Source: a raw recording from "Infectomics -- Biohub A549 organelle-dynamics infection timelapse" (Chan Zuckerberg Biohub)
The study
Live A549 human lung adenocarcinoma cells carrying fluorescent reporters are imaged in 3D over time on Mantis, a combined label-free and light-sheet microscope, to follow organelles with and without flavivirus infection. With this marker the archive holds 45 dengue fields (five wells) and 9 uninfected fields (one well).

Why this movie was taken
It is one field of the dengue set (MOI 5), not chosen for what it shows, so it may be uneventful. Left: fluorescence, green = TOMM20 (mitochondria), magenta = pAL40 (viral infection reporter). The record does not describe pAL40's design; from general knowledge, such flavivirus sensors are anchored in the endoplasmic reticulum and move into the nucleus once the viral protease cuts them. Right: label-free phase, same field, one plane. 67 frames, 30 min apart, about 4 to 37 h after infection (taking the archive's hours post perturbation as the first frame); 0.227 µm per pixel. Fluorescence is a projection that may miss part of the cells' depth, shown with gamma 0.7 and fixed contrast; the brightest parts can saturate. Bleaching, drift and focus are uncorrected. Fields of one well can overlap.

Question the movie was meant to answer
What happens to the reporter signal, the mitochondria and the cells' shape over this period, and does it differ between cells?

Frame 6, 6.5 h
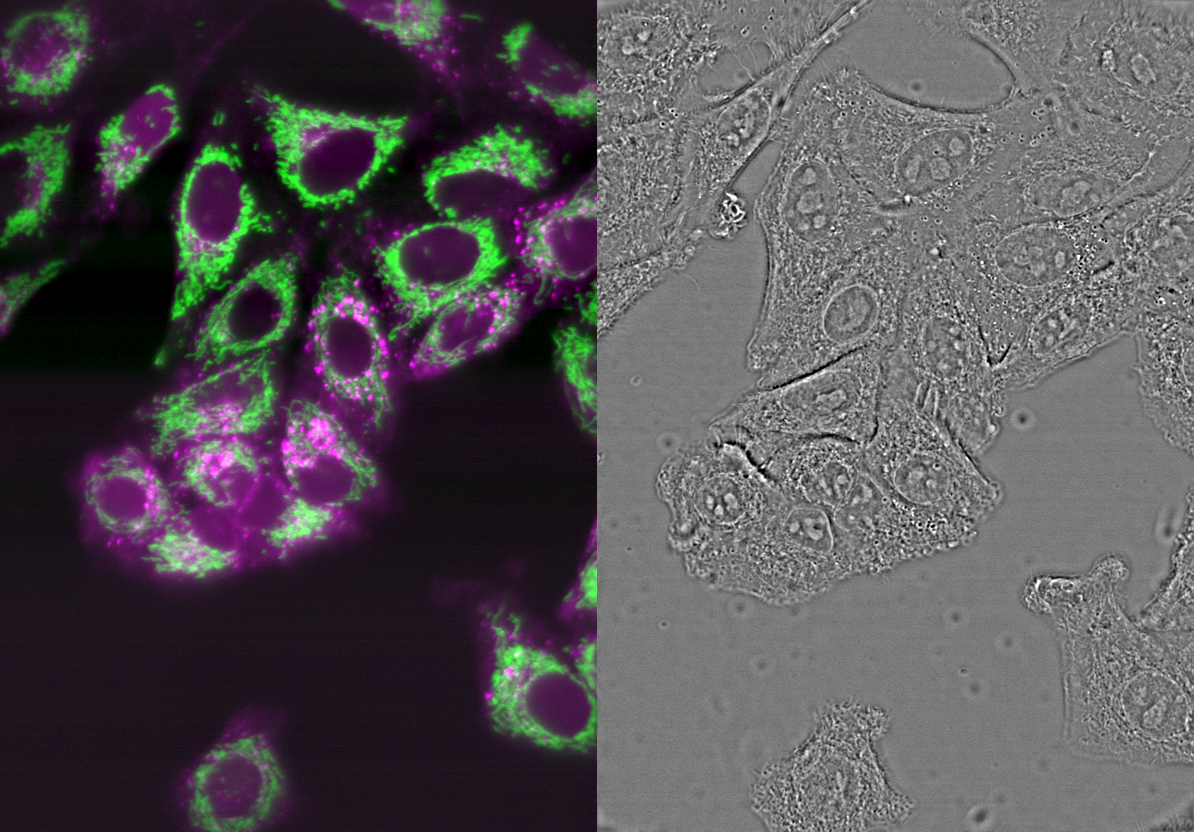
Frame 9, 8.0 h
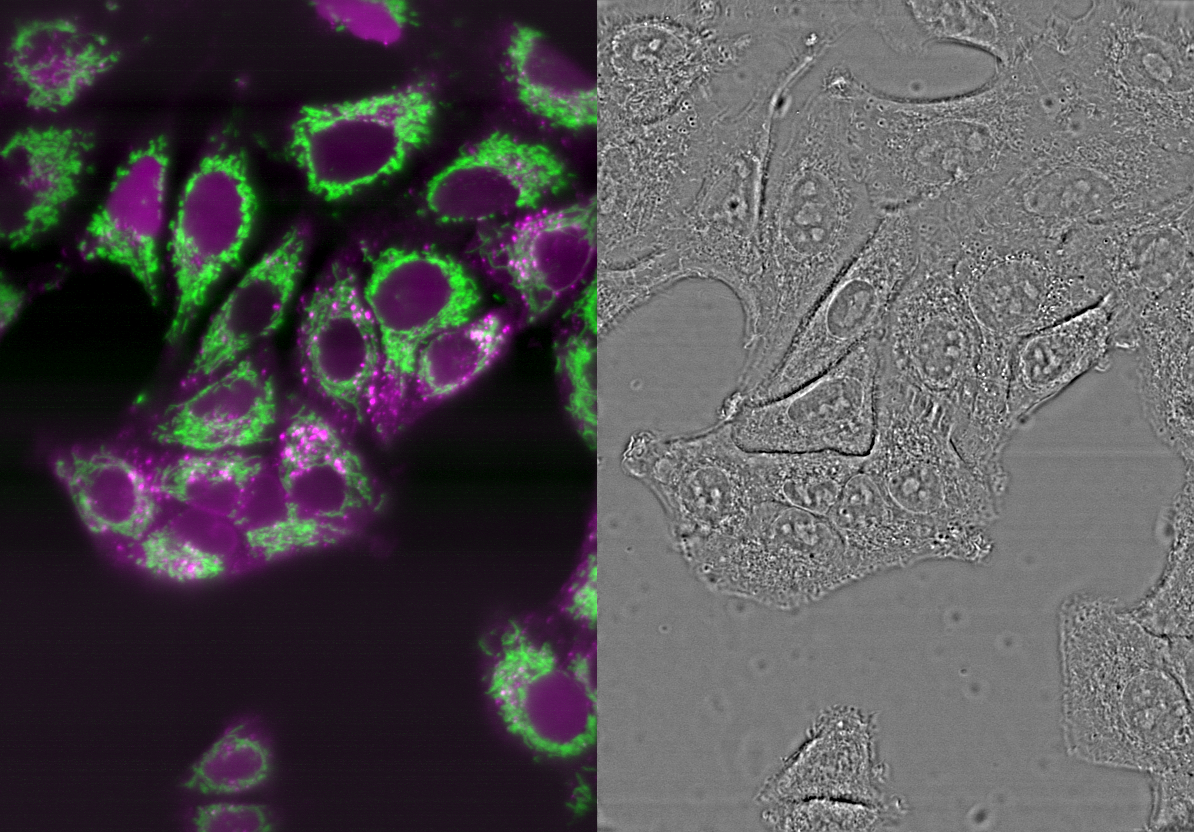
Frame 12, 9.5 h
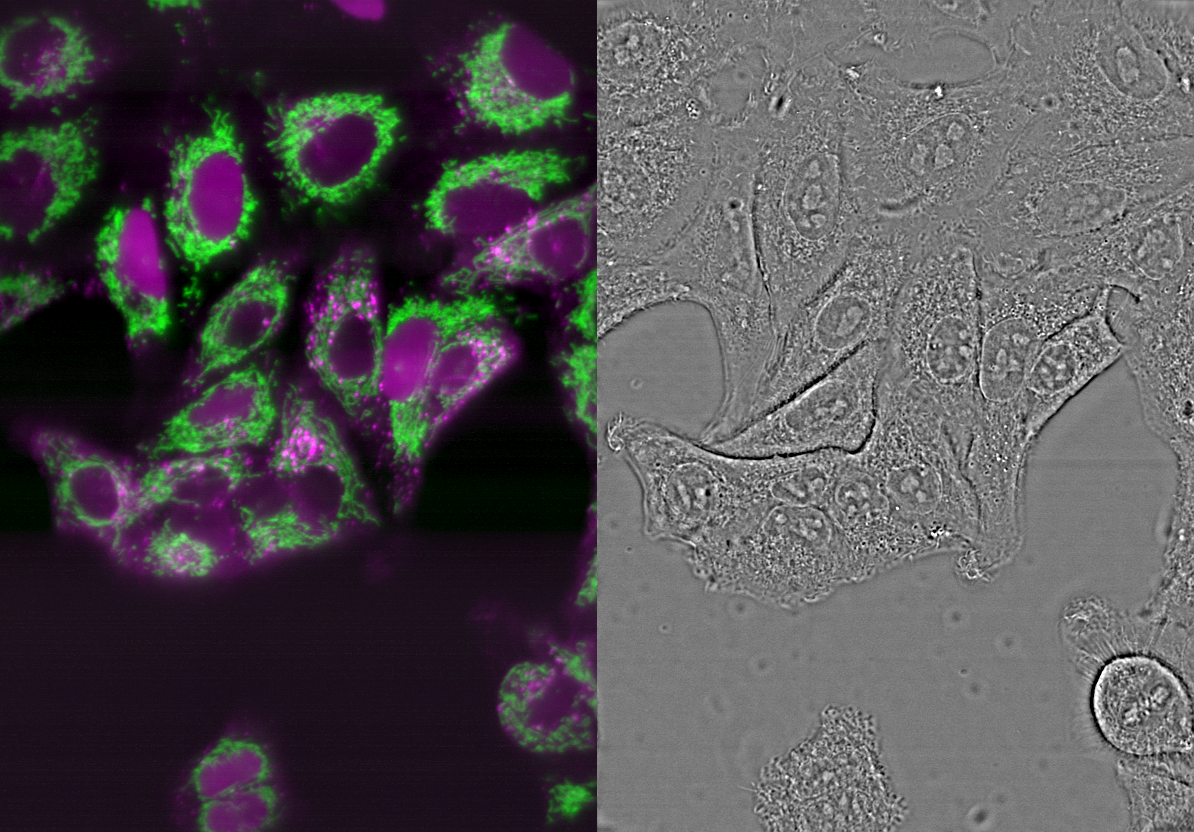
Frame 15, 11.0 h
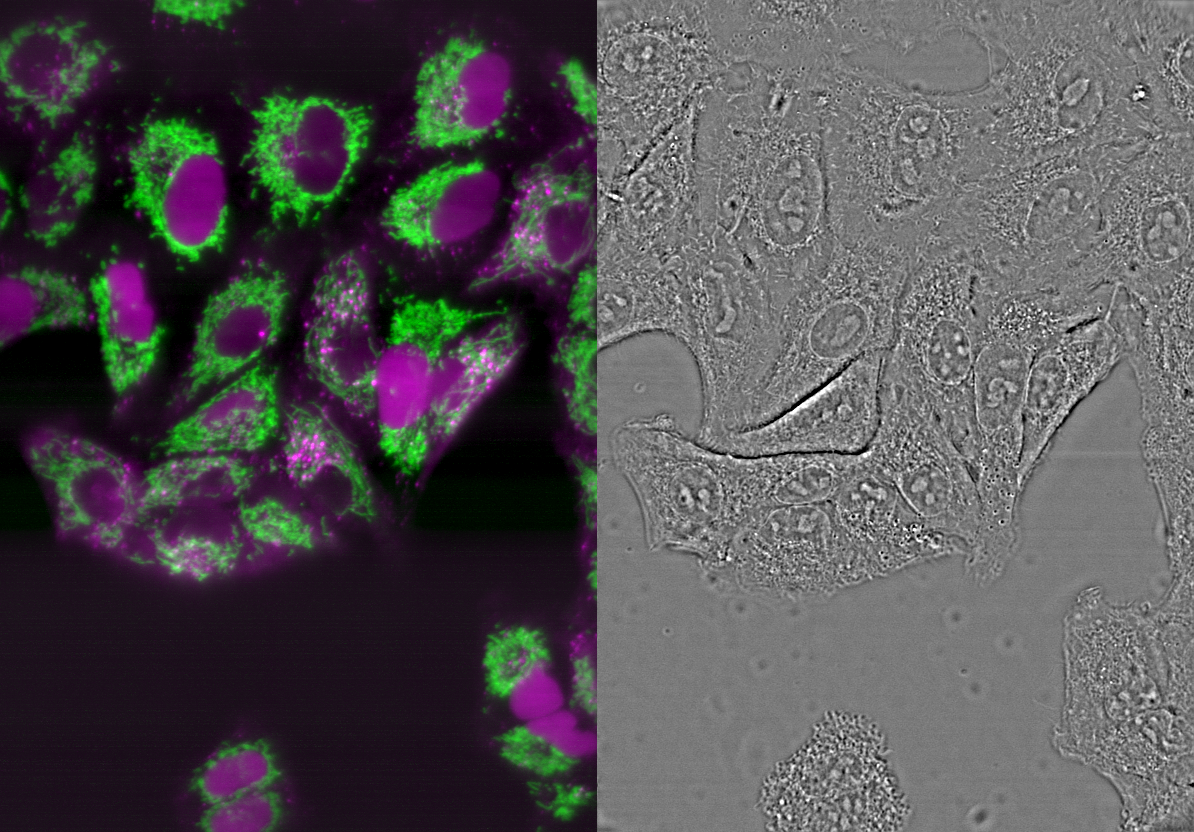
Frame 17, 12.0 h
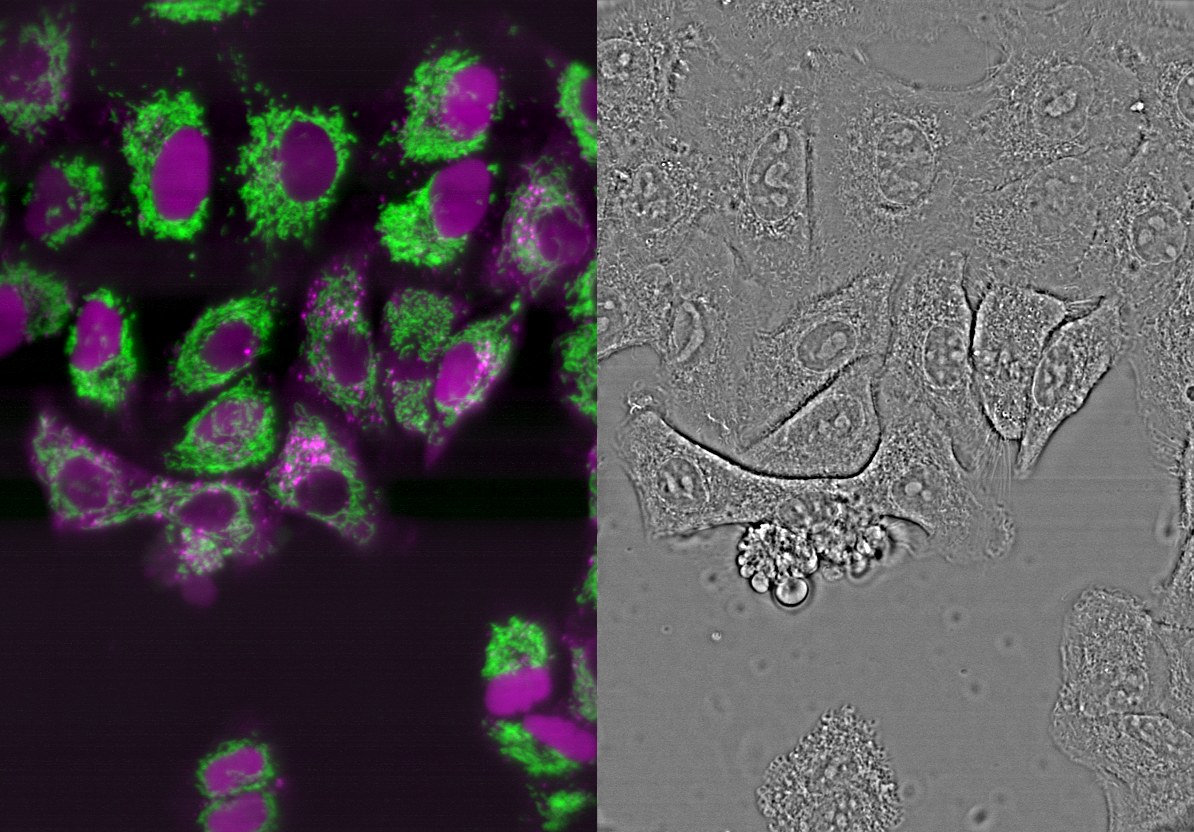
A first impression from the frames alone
The first reporter-positive cell, the most mobile cell and the cell that recovers from blistering appear to be the same cell. Seen: the bright nucleus of the migrating cell (from about 6.5 to 8 h) can be followed down the left side to the free edge (14 to 20 h). It then moves into the space left by the third death (21.5 h), turns into a spindle (22.5 h), vacuolates (28 to 30 h), shrinks to a narrow nucleus with almost no TOMM20 threads (33 to 34 h), and is broader again with mitochondria beside it at 36 to 37 h. No division is seen along this path. The notes treat these as separate cells. Inference: the earliest converter survives about 29 h of nuclear signal and may reverse a near-death state while keeping its nuclear pool, resembling anastasis. This argues against a fixed delay from protease release to death. Linking across neighbours is inferred.

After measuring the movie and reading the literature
An infected cell shrinks, blisters, then broadens again
In one dengue-exposed lung cell followed for 30 hours, the nucleus shrank and the surface blistered for about four hours as if the cell were dying, then the nucleus broadened and the blisters receded in the last 1 to 1.5 hours, but whether the cell truly recovered is untested.

What would decide whether this cell came back from death, namely caspase activity, membrane integrity, 3D volume and longer follow-up, cannot be measured here. What can be checked is whether it is one cell and what its form did.

It is one cell. It enters from the top left with reporter already in its nucleus at 6.5 h, moves down to the free edge, enters the space left by a dying cell at about 20.5-21.5 h and becomes a spindle. Its nucleus was followed in all 62 frames from 6 to 67 without division. A bar-shaped nucleolus labels it between about f38 and f56. At the largest late step, f64 to f65, the only nearby candidate is visible separately in its own corpse. It is not clearly the first converter.

The late episode is seen in this one cell. Vacuoles appear at f49-53. The projected nucleus falls from 171 to about 65 µm² and stays small for about 4 h, with large blisters in phase. At f65-67 the blisters recede, the nucleus reaches 152 µm² with a clear rim and nucleolus, and mitochondria appear beside it, though a nearby corpse leaves their ownership open. Other nuclei show no such dip.

The evidence on mechanism is mixed. Nuclear reporter was stable during the blistering, while it fell in three of three dying neighbours, quickly in two. But more than half of the tracked cell's own nuclear reporter had gone before blistering and did not return in mean intensity. Broadening coincides with a neighbour's collapse, which suggests release of space, yet the decline began before any adjacent late death. In well B2 a cell blistered for at least 8.5 h and then calmed, but without nuclear collapse, and its late fate is unclear. Another cell in this movie vacuolated and cleared within about 4 h.

The projection could have produced much of the fluorescence loss and return: perinuclear TOMM20 rose more than fourfold in 30 min. It could not produce the phase blisters.

I favour sub-lethal contraction and respreading (about 50%) over terminal swelling (20%) or anastasis (15%). Against a fixed delay from reporter release to death the case is fair but modest: this cell was still present about 30 h after its reporter entered the nucleus. The full sequence was found in none of three other dengue movies, nor in two coarsely sampled controls. Recovery after shrinkage and blebbing is known for drug-treated cells (PMC6170572); what is left as new is a single infected example, untested for cause.

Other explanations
Dying cell that swells at the end, or recovers only briefly: about 20%. For: vacuoles, lost pAL40, lost TOMM20, follow-up only 1-1.5 h. Against: clear nuclear rim and nucleolus, receding blisters, no loss of nuclear pAL40 at f65-67.

Anastasis (recovery after real caspase activation): about 15%. For: shrinkage, nuclear reduction, beaded mitochondria, blistering and re-expansion match its description. Against: no caspase or membrane reading; no stimulus was removed; blisters without death in the B2 cell.

Undecided mixture, including engulfment of the corpse pressed against the cell at f47-61: about 15%; one phase plane cannot show engulfment.

Questions of fact rather than mechanism. Identity swap: under 5%. Mitosis: excluded, nuclear signal never dispersed. Field-wide bleaching or focus loss: excluded as the whole cause. Repeated frames: none found.

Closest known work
Nearest opened: PMC6170572 (opened), review of anastasis. Cultured cells recover after mitochondrial fragmentation, nuclear condensation, shrinkage and blebbing once the stimulus is washed out. Same: kind of changes. Differs: chemical stimulus removed, caspase readouts, no virus. Left as new: one example of similar changes of form in a dengue-reporter-positive cell, without the tests that would make it anastasis.

PMC9640912 (opened), FlavER reporter in dengue-infected U2OS: nuclear entry from about 8 h. Same: type of sensor. Differs: 20 h of imaging; the passages returned do not describe death, blebbing or recovery.

PMC6414319 (abstract only): dynamic versus apoptotic blebbing in stem cells; attachment stops the dynamic kind. Same: reversible blebs. Differs: uninfected, freshly plated.

PMC9555206 (abstract only): Zika-induced vacuoles as a signature of paraptosis. Same: vacuoles in flavivirus infection. Differs: cell type, virus, no reversal mentioned.

PMC6177207 (abstract only): survival of flavivirus-infected cells depends on BCL-XL. No single-cell recovery in the abstract.

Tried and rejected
Identity swap: rejected by continuous track and the separately visible neighbour. Mitosis: rejected. Field-wide bleaching or focus loss: rejected as whole cause by other nuclei. Repeated frames: none found. Automated phase-texture search: dominated by debris, edges and mitoses and cut off, not used. Nuclear-dip search: finds the main case; nine other inspected sites were not recoveries. "First converter": not upheld. My first draft said the cell kept its nuclear pool throughout and that the B2 cell "lived on"; both were too strong: the pool more than halved before blistering, and the B2 cell's late fate is unclear, as its island retracted and debris appeared at f52-56.

